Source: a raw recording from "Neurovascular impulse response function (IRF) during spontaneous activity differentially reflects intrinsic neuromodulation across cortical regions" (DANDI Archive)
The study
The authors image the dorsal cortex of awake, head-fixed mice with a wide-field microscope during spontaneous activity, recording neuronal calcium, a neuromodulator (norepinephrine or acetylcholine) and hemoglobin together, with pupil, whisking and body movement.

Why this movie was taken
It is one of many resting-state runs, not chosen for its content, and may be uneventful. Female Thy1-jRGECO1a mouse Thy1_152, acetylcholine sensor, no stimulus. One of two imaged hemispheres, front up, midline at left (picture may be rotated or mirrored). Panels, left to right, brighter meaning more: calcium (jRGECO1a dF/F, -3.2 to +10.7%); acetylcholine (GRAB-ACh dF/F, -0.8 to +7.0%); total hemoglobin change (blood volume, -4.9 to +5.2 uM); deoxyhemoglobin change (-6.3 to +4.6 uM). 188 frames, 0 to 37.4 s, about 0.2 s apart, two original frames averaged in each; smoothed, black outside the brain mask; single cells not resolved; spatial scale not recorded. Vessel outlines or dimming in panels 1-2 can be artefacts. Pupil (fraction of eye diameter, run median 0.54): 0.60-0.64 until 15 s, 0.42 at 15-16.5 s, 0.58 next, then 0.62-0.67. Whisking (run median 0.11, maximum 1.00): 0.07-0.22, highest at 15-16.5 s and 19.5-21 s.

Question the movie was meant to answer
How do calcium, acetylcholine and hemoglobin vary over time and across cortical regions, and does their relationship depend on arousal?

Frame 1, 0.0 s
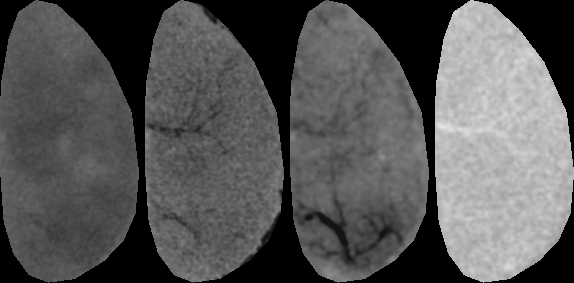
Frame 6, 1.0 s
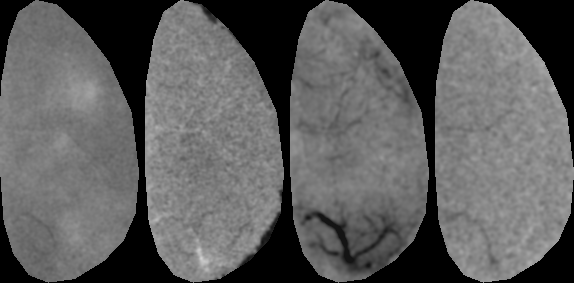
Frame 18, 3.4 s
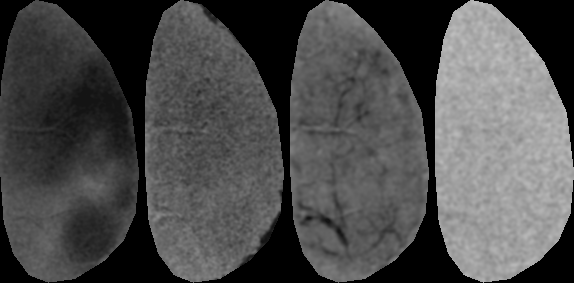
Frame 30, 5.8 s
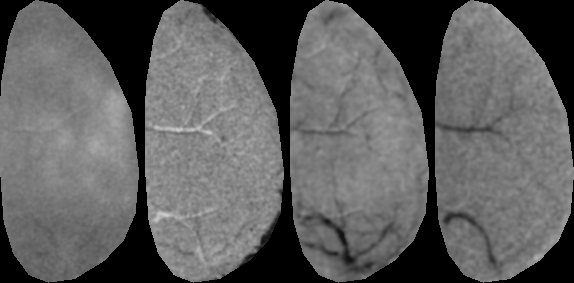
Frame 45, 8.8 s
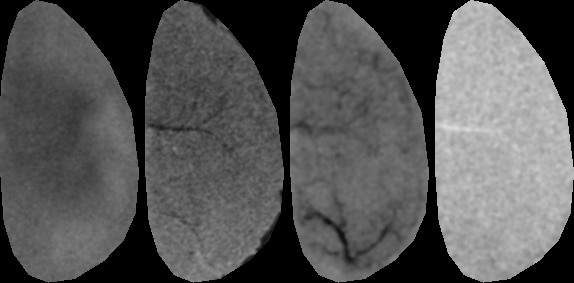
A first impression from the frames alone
Fast, nearly uniform oxygen swings that regional calcium does not explain. Seen: deoxyhemoglobin moves from near baseline at 3.4 s to a hemisphere-wide high at 4.2 s, falls by 5.8 s, and swings again around 8.4-8.8, 10.6-11.6 and 13.6-14.8 s. The pattern is almost flat in space, while calcium is patchy and often falling as deoxyhemoglobin rises. Total hemoglobin changes less conspicuously at 3.4-4.2 s. Veins swing further than tissue, which argues for real blood rather than a lamp fluctuation. Known: breathing, arterial pressure and vessel tone can all change cortical oxygenation. Inference: breathing or pressure may drive these swings, faster than classic 0.1 Hz vasomotion.

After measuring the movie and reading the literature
Whole-cortex oxygen swings follow blood volume, not calcium
In resting awake mice the amount of oxygen-depleted blood rises and falls every few seconds almost evenly across one hemisphere, usually shortly after blood volume dips and only loosely tied to the recorded nerve-cell activity, as already described swings in vessel width and blood flow would do.

What cannot be tested comes first. Vessel diameter, flow, breathing, pressure and arterial saturation were not recorded, and the area outside the brain is masked, so no cause is shown.

What is seen is real. Hemisphere-mean deoxyhemoglobin rises from 0.4 to 3.7 uM between 3.4 and 4.4 s, falls to -1.75 by 5.8 s, and peaks again near 8.6, 10.4, 13.2 and 15.0 s. The global mean accounts for 96% of block variance here and 90-98% in the five other movies. In six of six tested swings every block moved the same way, while calcium a second earlier was patchy. Gain maps draw the veins, which swing about 1.75 times as far. A posterior-vein delay, however, appears in only 2 of 5 swings relative to nearby tissue.

The first reader missed that total hemoglobin moves first. It leads deoxyhemoglobin in 6 of 6 movies, and its trough precedes the peak in 32 of 37 events; in this clip 5 of 7. The lead survives without filtering and under simulated spectral crosstalk, but its size then ranges from 0.19 to 0.98 s, so only the order is claimed. Narrowing vessels, lower flow and accumulation of deoxygenated blood is my inference. Breathing-driven desaturation does not need a prior volume fall; pressure or carbon dioxide remain possible.

Calcium is a partial predictor. It dips before 28 of 37 peaks, and 7 of 7 here, the usual coupling sign, though chance was not computed. So calcium falling while deoxyhemoglobin rises does not show uncoupling. Models trained elsewhere correlate 0.61-0.73 with the first 15 s but predict less than a third of the 4.4 s peak. Above 0.1 Hz, calcium explains 0.14 here; planted controls show a dominant drive would have been found. Lagged volume does better in 6 of 6 movies above 0.1 Hz. Unfiltered, it does so in only 4 of 6, and calcium is slightly ahead in this clip (0.37 against 0.35). Deoxyhemoglobin's own past predicts about as well; volume adds to it in 5 of 6 movies, calcium in 3.

Processing could have shaped the lag: frames are averaged in pairs, sampling at 10 Hz may alias heartbeat, and excerpts are 28-37 s. It is unlikely to have created vein-shaped, hemisphere-wide swings in six movies.

None of this is new in kind. The archive abstract already says calcium-based prediction fails at high arousal and points to norepinephrine and vasoconstriction. PMC8282088 describes a 0.1-0.3 Hz oxygen component near the vasomotion frequency, weakly tied to neural activity. PMC4922613 describes global volume fluctuations. The observation is sound and ordinary; the proposed breathing or pressure cause is unproven.

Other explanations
(a) Arterial pressure, heart output or CO2 acting on vessels or passively: about 18%. Needs a pressure or flow record; not testable. For: global and fast. (b) Breathing-driven arterial desaturation: about 10%. Needs respiration and arterial saturation; not testable. For: breathing does change cortical oxygen (PMC6893036). Against: it does not need a preceding volume fall, seen in 32 of 37 events; 5 of 37 lack it. (c) Recorded neuronal activity as the whole cause: about 7%. For: calcium dips before 28 of 37 peaks; r 0.61-0.73 in the first 15 s; R2 0.65 in the sister run. Against: R2 0.14 here, most of the 4.4 s peak missed, near zero in 2 of 6 movies. Interneurons or other cells not reported by Thy1-jRGECO1a are untested. (d) Lamp, heartbeat aliasing or spectral-inversion artefact: about 5%. Against: vein-shaped gain map in 6 movies and lead sign kept under crosstalk. Raw reflectance outside the brain is masked, so the first reader's own refuting test cannot be run.

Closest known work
Nearest: PMC8282088 (opened, passages): awake-mouse cortical oxygen has a band-limited 0.1-0.3 Hz component near the rodent vasomotion frequency, weak coherence with neural activity, and 1/f-like fluctuations that persist when local activity is suppressed. Same band and weak neural link; differs in point electrodes rather than a hemisphere map with HbT. What is left as new is only a map of its uniformity and a volume lead of uncertain size. PMC4922613 (opened, passages): large global blood-volume component in awake mouse cortex, correlated with pupil; no calcium or HbR. PMC6893036 (opened, passages): breathing modulates cortical oxygenation, mostly around locomotion. PMC10592480 (opened, passages): Thy1-jRGECO1a mice with HbO/HbR mapping; names non-neuronal influences and 1-4 Hz breathing artefacts. PMC11177117 (opened, passages): an imaging system with these sensors, 525/625 nm at 10 Hz. PMC7758068 (abstract only): large volume oscillations in sleep.

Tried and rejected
Artery mask from HbT gain: no pixels. Posterior-vein delay: relative to local tissue in only 2 of 5 swings, and 0.07-0.10 s over the clip, under one frame, so not used as evidence. Spatial match of HbR rise to preceding calcium change: r -0.56 to +0.29, inconsistent. Local-block calcium no better than global: 0.12 against 0.15. HbT prediction with zero lag: unfair, replaced by lags of 0.4 s or more. Fixed 0.4-0.6 s lead: withdrawn as a number, 0.19-0.98 s under crosstalk. Projection and averaging: pair averaging to 5 Hz blurs lags below 0.2 s; 10 Hz sampling could alias heartbeat; excerpts of 28-37 s hold 4-7 events each and were drawn, in five of the six, from the half of the run with most pupil change. Last search refused.

